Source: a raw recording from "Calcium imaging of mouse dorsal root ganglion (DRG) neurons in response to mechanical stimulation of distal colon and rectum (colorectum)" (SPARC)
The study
The authors image whole DRGs (T12 to S1) ex vivo, still connected to the colorectum, while stimulating it mechanically (distension, mucosal shear) and then chemically, to characterise colorectal sensory neurons and map where they lie.

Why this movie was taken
One of many recordings in a systematic survey, not chosen for its content. L5 DRG of a male mouse, 25.8 weeks, zymosan group. VGLUT2 sensory neurons express GCaMP6f (brighter when calcium rises); widefield. The stimulus, read from the file name, is fluid flow along the colorectal lining; onset times are not recorded. 'Lyr2' may mean a second focal layer (unsure). Top: fluorescence, reduced in size. Bottom: same field, aligned, showing each spot's rise over baseline relative to its surroundings (black none, white 4%), lightly smoothed; it hides field-wide changes, and movement, focus shifts or debris can light it up. Rings or crescents there during tissue shifts are probably dust. 175 frames, 0 to 34.8 s, one in 12 kept, so brief events can be missed. The record's frame rate and pixel size do not fit this file; scale unknown. Only a small share of a ganglion's neurons serve the colon.

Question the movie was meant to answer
Do any neurons in this ganglion change calcium during colorectal mucosal shear, and if so which, where and when?

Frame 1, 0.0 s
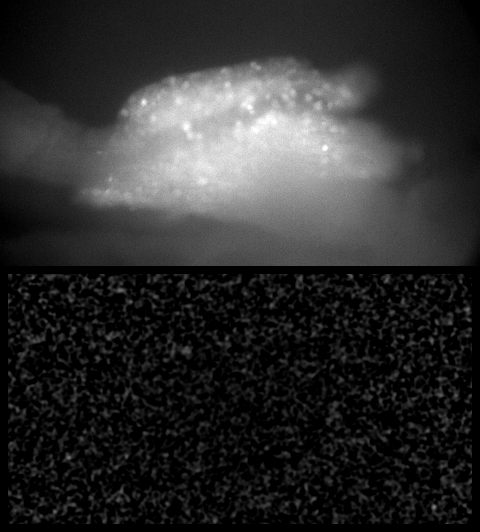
This L5 dorsal root ganglion houses the cell bodies of sensory neurons, each sending one axon branch to the periphery and another to the spinal cord. Mechanical force on a colorectal ending can open mechanosensitive channels; if spikes follow and invade the soma, voltage-gated calcium channels open and GCaMP6f in these VGLUT2 neurons brightens, typically within a fraction of a second, then fades over a second or so. Fluid flow along the lining should favour endings in or near the mucosa, and zymosan, known from other work to sensitise colorectal afferents, might lower their thresholds. Since mouse colorectal afferents concentrate in thoracolumbar and lumbosacral ganglia around T13–L1 and L6–S1, L5 may contain few or no responders.

At this moment the ganglion appears quiet. Round somata crowd its upper margin and scatter through its body, while dimmer, cell-poor tissue extending from both ends is probably nerve and root. A few somata stand out, but steady brightness could reflect more indicator, higher resting calcium or better focus, so it does not show firing. The rise map holds only faint speckle, as strong off the ganglion as on it, with no convincing soma-shaped rise.

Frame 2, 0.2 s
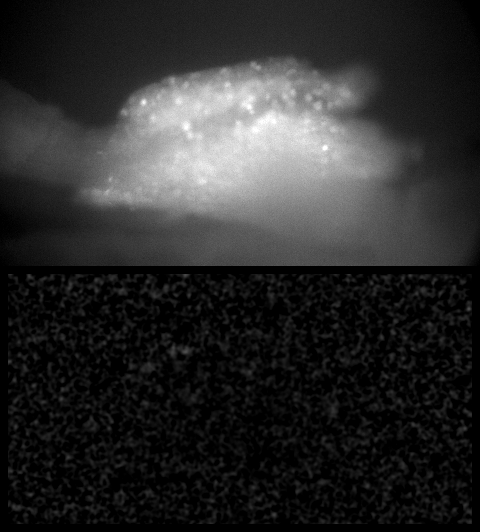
The ganglion's sensory neurons stay quiet over this fifth of a second. The same somata stand out at the same brightness, and none shows a new calcium rise beyond the flicker between frames. The rise map's speckle is weaker overall but still extends off the ganglion, so the weakening says nothing about neuronal calcium. A very faint patch near the crowded upper margin sits roughly where the previous frame also had slight signal. It is too weak and ill-defined to assign to a soma, though it is worth watching, since a true GCaMP6f response should sharpen into a cell-sized spot and then decay.

The silence does not yet count against mucosal sensitivity. Flow may not have started, and few L5 neurons are likely to serve the colon. Responding cells could also lie out of focus, or fire too few spikes to raise somatic calcium detectably.

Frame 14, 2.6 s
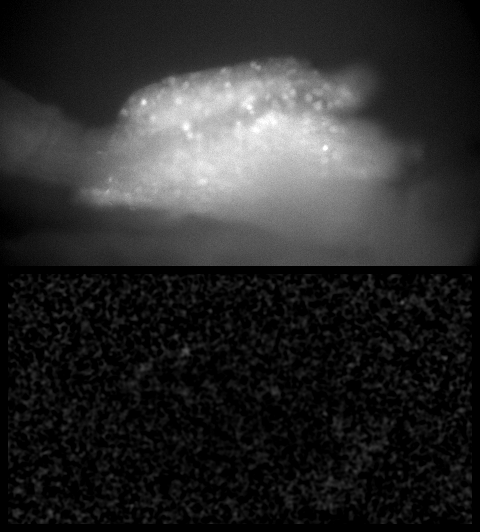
The sensory neurons show no clear calcium response over these 2.4 s: the bright somata hold steady, and no cell-sized rise builds up and then decays. The faint patch by the crowded upper margin does keep returning at about the same place, fading near 1.0 s and showing again afterwards, so pure noise is now a less likely explanation. It stays at roughly one percent and does not grow. A soma there with slightly raised or fluctuating calcium is possible, but a small shift of bright cells against the ganglion edge would look similar. Nothing links it to flow, since it was there from the start.

A broader, very weak haze now lies along the lower flank, toward the cell-poor tissue. Having no soma-sized core, it more likely reflects slight tissue movement or defocused light than a neuron firing. If shear has begun, it has not yet visibly recruited any neuron in this focal plane.

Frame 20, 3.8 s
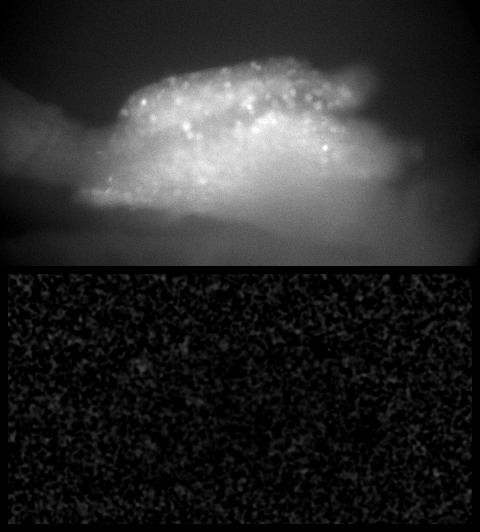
The sensory neurons still give no identifiable calcium response over these 1.2 s: the bright somata hold steady and no rise stands out clearly as a single cell. The haze below the lower flank strengthens slightly around 2.8 s as a slanting band, changes shape, and is gone by about 3.6 s. A fade of that length could fit GCaMP6f decay, but the band is far broader than a soma, never forms a core, and lies over blurred, cell-poor tissue. Slight tissue movement or out-of-focus material passing through is therefore more likely than firing.

Near the upper margin, the weak signal was really two spots. One has largely faded, while the other, close to a bright soma near the ganglion's end, remains faintly visible at 3.8 s. A small calcium fluctuation there is possible, but a slight shift of that bright cell could look the same. Neither spot can be tied to shear.

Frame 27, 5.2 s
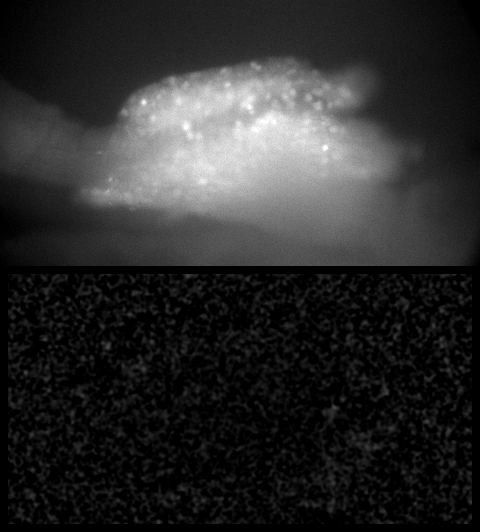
A new weak signal appears in the ganglion, but it falls short of a convincing neuronal response. Between 4.4 and 4.8 s a compact patch of roughly one percent arises beside the brightest soma, near the end opposite the earlier upper-margin spots. It stays put through 5.0 s and is slightly weaker and smaller by 5.2 s. An abrupt onset followed by slower fading would fit a few spikes raising calcium in one cell. The patch is centred nearly one soma width from the middle of the bright cell, whose own signal rises by less than half a percent, so a dimmer neighbour is the likelier source.

However, a broad haze spreads over the nearby lower flank by 5.2 s. It follows the patch rather than preceding it, but a slight tissue or focus shift could still have produced both. The upper-margin spots flicker again around 4.0–4.2 s, then weaken. With flow onset unknown, none of this can be assigned to shear.

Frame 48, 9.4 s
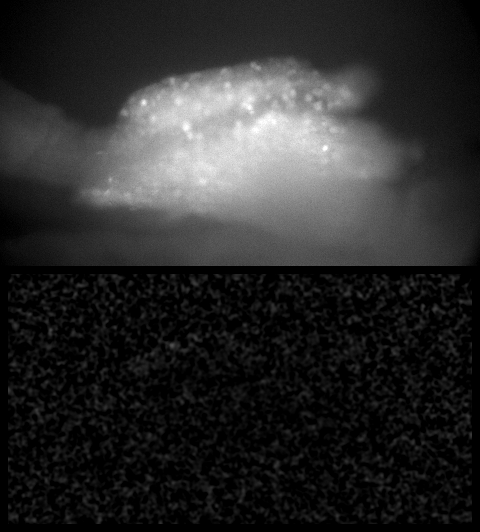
One cell in the lower body of the ganglion may have had a small calcium rise, while the other sensory neurons give no clear response over these 4.2 s. A compact spot emerges there from a weak shoulder after 5.4 s, reaches about one percent at 6.4–6.6 s and fades by about 7.2 s. Building and fading in one place suits a few spikes in a dim or defocused soma, but the signal is small and no soma visibly brightens. The patch beside the brightest soma is no longer distinct by 6.0 s, which could fit GCaMP6f decay, though firing there remains unproven. The haze over the nearby lower flank outlasts it, changing shape through 7.2 s and vanishing by 8.0 s; so broad a signal over blurred tissue is more like slight movement or defocused light than one neuron's calcium.

At the ganglion's upper edge, near the earlier flickering sites, a small spot peaks at 7.6–7.8 s and again at 9.2–9.4 s, with weaker haze beside the bright soma nearby. A calcium fluctuation is possible, but movement of the edge could mimic it. No recruitment by shear is evident.

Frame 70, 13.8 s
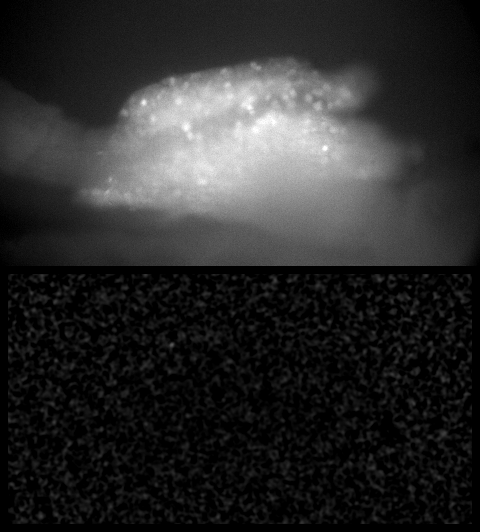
The sensory neurons remain quiet over these 4.4 s: the bright somata hold steady, and no cell-sized rise among them builds and decays. The haze beside the bright soma near the upper margin weakens, and neither the lower flank nor the brightest soma at the opposite end shows any renewed signal.

The one recurring site is the small spot on the ganglion's upper edge. It brightens to about one percent at 10.4–10.8 s, sinks to near the speckle level from about 11 to 12.6 s, and is visible again around 12.8–13.0 s and at 13.8 s. Brief returns about two to three seconds apart could be small calcium fluctuations in one cell, but the spot lies where bright tissue meets dark background, so slight edge movement would look the same. It was already flickering earlier and is no stronger now, so it does not look like a neuron newly recruited by shear. If flow is on, it is not driving a detectable calcium rise in this focal plane.

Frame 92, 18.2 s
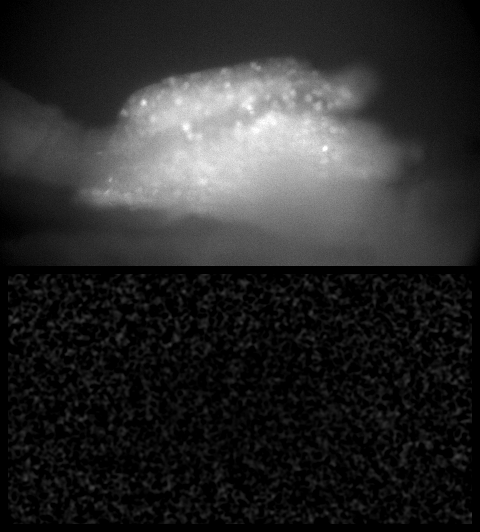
The sensory neurons still show no clear calcium response over these 4.4 s, with the bright somata holding steady and no cell-sized rise among them growing and then decaying. The upper edge flickers on, but not always at one place. The earlier spot is visible from 14.0 to 14.8 s and again at 15.8 s. A second one, about a soma width away and just outside the ganglion's edge, is weak at 15.6–16.0 s, peaks near one percent at 17.0 s and is gone by 17.4 s. A spot over the dark surroundings cannot readily be a soma in the ganglion, and two neighbouring sites flickering along one boundary fit slight edge movement, or defocused material beside it, better than calcium in one cell.

A very faint patch lies beside the brightest soma at 16.0 s, near its 4.4–5.2 s position, and is gone by 16.8 s. It barely exceeds the speckle, so it is not evidence of repeated firing. By 18.2 s the ganglion looks almost uniformly quiet, with no sign of recruitment by shear.

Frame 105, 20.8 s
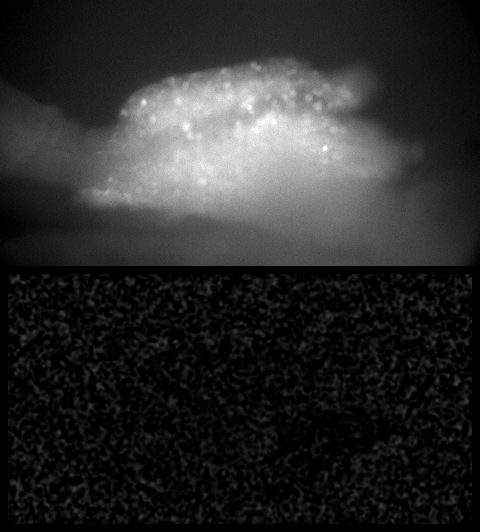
One cell in the lower body of the ganglion may be having another small calcium rise, the most response-like signal for some time. A compact spot, absent at 19.0 s, is clear at 19.4 s, reaches just over one percent at 19.6 s, is fainter at 20.0 s and is lost in the speckle by 20.4 s. A fast rise and a fade within a second fit GCaMP6f after a few spikes. It lies at the same place as the spot of 6.2–7.0 s, toward the end away from the brightest soma, and the repeat makes passing debris less likely. No soma visibly brightens, so the cell would be dim or slightly out of focus. The same place also flashes in other recordings of this ganglion, under distension as well as flow, so its activity is not specific to shear and may be spontaneous.

The upper edge flickers again as a speck at 20.4 s. By 20.8 s, below the brightest soma, a darker patch with faint curved edges suggests dust or a slight tissue shift rather than a calcium change.

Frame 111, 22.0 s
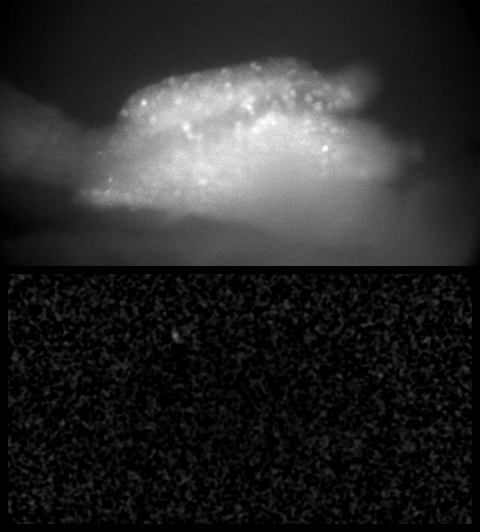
One sensory neuron among the crowded somata in the upper part of the ganglion may have had a very small calcium rise. A compact, cell-sized spot of about one percent appears abruptly there at 21.4 s, weakens by 21.6 s and is lost by 21.8 s. That course suits a spike or two in one soma, away from the ganglion's edge. The same place flashes briefly in two other recordings of this ganglion, one of flow and one of distension, so spontaneous firing is at least as likely as a response to shear.

A brighter signal builds at the upper margin, from a speck at 21.2 s to one of the clearest spots there so far at 22.0 s. It lies just outside the ganglion's edge, over dark surroundings where small changes in light look large, and no soma is visible beneath it. Edge movement or defocused material is therefore likelier than a neuron. The dark patch below the brightest soma shrinks and is essentially gone by 21.4 s, fitting a passing disturbance. Neither spot can be tied to shear.

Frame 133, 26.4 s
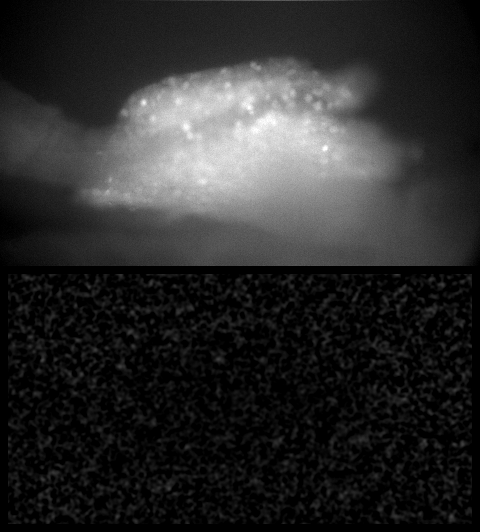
One sensory neuron in the upper middle of the ganglion probably had a brief calcium rise, the most neuron-like signal so far. A compact, cell-sized spot is absent at 25.0 s, clear at 25.6 s and only faintly present at the same place by 26.4 s. An abrupt onset and a fade within about a second fit GCaMP6f after a few spikes invade one soma. The spot lies among somata, away from the edge, and neighbouring bright cells show no matching signal, so tissue shift is less likely. Its fluorescence rises about two percent over its surroundings, too little to see by eye, so the cell is probably dim or out of focus. It is a different cell from the one that flashed at 21.4 s, which lies about six soma widths away.

The signal just outside the upper edge peaks at 22.2 s, weakens by 22.6 s and flickers faintly until about 23.4 s; its place beyond the edge still favours movement over calcium. Weak haze below the brightest soma at 22.8 s, and again at 26.4 s, is too broad for one cell. With flow onset unknown, a single small transient could be shear-evoked or spontaneous.

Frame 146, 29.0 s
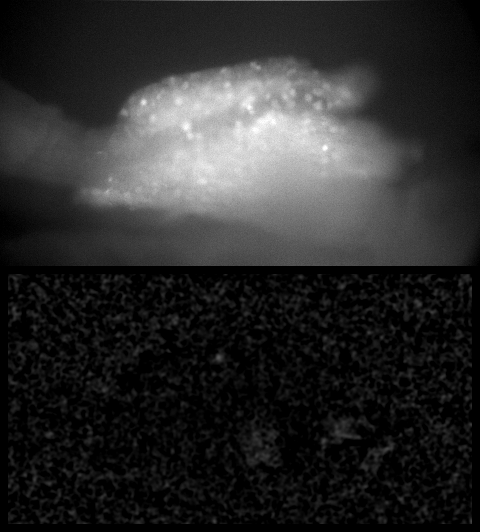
One sensory neuron in the upper middle of the ganglion is probably firing again, which strengthens the earlier reading of a brief calcium rise there. The faint residue at 26.4 s stays near the speckle level at 26.8 s, begins to return at 27.2 s, is clear at 27.6 s and strongest at 28.2 s. It has dropped sharply by 28.6 s and is modestly visible again at 29.0 s. Repeated rises and sub-second fades at one compact site fit small bursts of spikes invading the same soma, and make passing debris less likely. The rise remains about one to two percent, without obvious brightening of a soma, so a dim or slightly out-of-focus cell is plausible.

By 29.0 s, broad patches and a streak appear below the brightest soma and along the lower flank, more like dust or a slight tissue shift than neurons. The upper-middle rise preceded them, so this disturbance did not cause it. Repeated activity could be flow-evoked or spontaneous; the unknown onset leaves both open.

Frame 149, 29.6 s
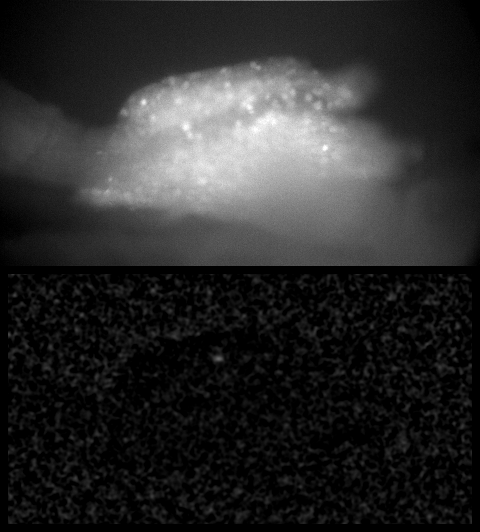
One sensory neuron in the upper middle of the ganglion probably fires again, its third rise in about four seconds. The spot left at 29.0 s strengthens by 29.2 s, stays clear at 29.4 s and is slightly weaker and flatter at 29.6 s. Because the new rise begins before the last one has fully faded, somatic calcium may be staying raised under repeated small bursts of spikes, with GCaMP6f blurring them together. No soma visibly brightens, so the cell may be dim or lie slightly out of focus.

The broad patches and streak below fade by 29.2 s and are gone by 29.4 s while the spot persists, which separates the two and supports passing dust or tissue shift for the patches. However, a dark band with a faint rim appears along the nearby upper margin at 29.4–29.6 s, so a slight shift there could be distorting the spot. Repeated firing could follow flow or be spontaneous, and no other neuron visibly joins in.

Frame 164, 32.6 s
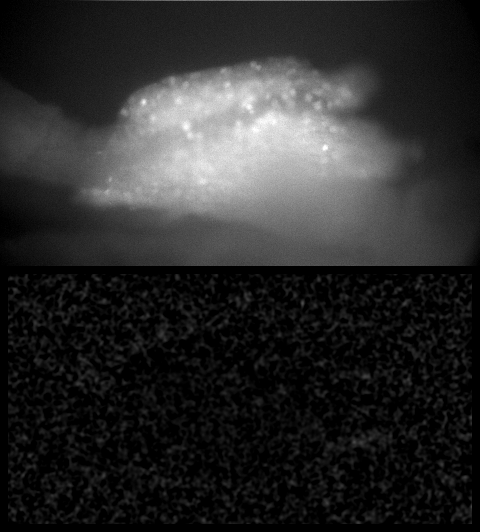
The probable active neuron in the upper middle of the ganglion falls quiet, and another cell briefly lights up as it does. The first cell's spot, clear at 29.6 s, is weaker by 30.0 s and lost in the speckle by 30.6 s, with no return through 32.6 s. A fade within about a second fits GCaMP6f decay once spiking stops, and ends a run of about three small rises over four to five seconds. Such a bout could mean the flow changed, the ending adapted, or spontaneous firing paused.

The second, compact spot rises to just over one percent at 30.2–30.4 s and is almost gone by 30.6 s. It lies among the crowded somata where a spot flashed at 21.4 s, about six soma widths from the first cell, so it is probably another neuron having a second tiny transient. Two flashes nearly nine seconds apart do not resemble a sustained response to flow. A speck just outside the upper edge at 30.6 s, beside the lingering dark band, is more likely edge movement, and the broad haze below the brightest soma at 32.6 s has no soma-sized core.

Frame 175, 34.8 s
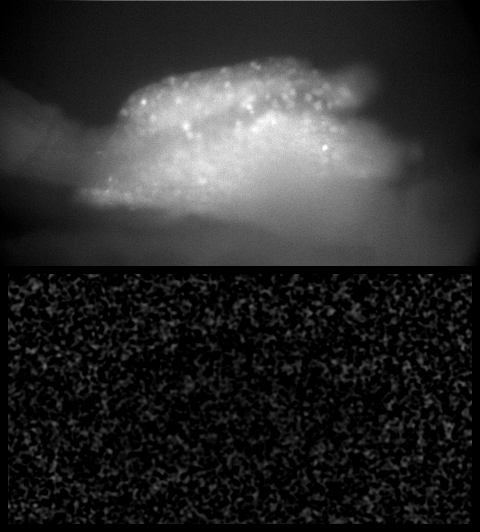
The sensory neurons stay quiet to the end of the recording. The probable active cell in the upper middle of the ganglion does not fire detectably again, so its bout remains about three small rises between roughly 25.6 and 30 s. The haze below the brightest soma strengthens into a slanting band at 33.0 s, fades by 33.6 s and returns faintly at 34.4 s. Coming and going over blurred tissue without a soma-sized core, it fits slight movement or defocused material better than firing. A speck at the upper edge at 33.8 s is another brief flicker there. The stronger speckle at 34.8 s covers tissue and background alike, so it is noise, not calcium.

In this focal plane, then, one neuron probably fired a short bout and two others may have had isolated tiny transients, none with a visibly brightening soma. Without the flow onset, shear-evoked and spontaneous firing cannot be separated. Such sparse activity fits L5's minor role: in an earlier survey with this method, 7 of 791 colorectal afferents lay in L5, and all seven answered only strong distension, not flow (PMC6513768). Repeating the flow with known timing would test whether these cells respond.

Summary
Colorectal sensory neurons keep their somata in ganglia such as this one. Force on an ending can trigger spikes, and when these invade the soma, calcium enters and GCaMP6f brightens. Over 34.8 s the ganglion was nearly silent. The best candidate is a compact site among somata in the upper middle of the ganglion. It rose at 25.6 s, again at 27.6–28.2 s and again at 29.2–29.4 s, then faded by 30.6 s and stayed quiet. This fits one neuron firing small bursts.

Two other cell-sized sites each flashed twice at about one percent: one in the lower body at 6.4–6.6 and 19.6 s, the other among crowded somata, about six soma widths from the first, at 21.4 and 30.2 s. Repeats at one place favour dim neurons over debris. A single patch beside the brightest soma at 4.4–5.2 s is less certain. Spots flickering on and just outside the upper edge probably reflect edge movement, and broad patches and streaks along the lower flank, as at 29.0 s, dust or tissue shift.

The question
The movie answers this only partly. One neuron in the upper middle probably changed its calcium, with about three rises between 25.6 and about 30 s; the spot is clear at 25.6, 28.2 and 29.4 s, modest at 29.0 s, and absent at 18.2 and 34.8 s. The rise was only about two percent, with no visibly brightening soma, so even this cell is not certain. Two further sites possibly had tiny transients. Whether shear caused any of it cannot be judged, because flow onset is unknown. Other recordings of this ganglion argue against a strong link: the lower-body site also flashed in two distension recordings and another flow recording, and the crowded-somata site in one of each, while the upper-middle cell was silent in all three, including the other flow test. In an earlier survey no L5 colorectal afferent answered flow (PMC6513768), though that does not exclude it after zymosan. Cells out of focus or firing very few spikes could have been missed.

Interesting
1. The upper-middle neuron rose repeatedly, one to three seconds apart, then stopped. This could reflect irregular flow, colon contractions, an adapting ending or spontaneous bursting. Confidence is low to moderate. Repeated timed flow with colon pressure recorded, then nerve cut or local anaesthetic, would separate these.

2. The two weaker sites flash sparsely whether the colon is distended or perfused, which suggests spontaneous firing. In mouse L4 ganglia, about 10% of neurons were spontaneously active in controls and about 32% a day after an inflammatory paw injection (PMC11017743). Confidence is low to moderate, since the flashes are tiny. Recording without any stimulus, in zymosan and saline mice, would test it.

3. The upper-middle bout had no matching rise in neighbouring somata. Colonic inflammation can increase gap-junction coupling among satellite glia around different neurons (PMC4602093); this bout gives no sign of spread, though weak coupling would be invisible. Confidence is low. Stimulating single cells with and without gap-junction blockers would test it.

4. Somata differed widely in steady brightness, and the brightest showed no rise above half a percent. It may carry more indicator, have higher resting calcium, be damaged or simply lie in focus. A depolarising potassium challenge and a viability dye would help distinguish these.

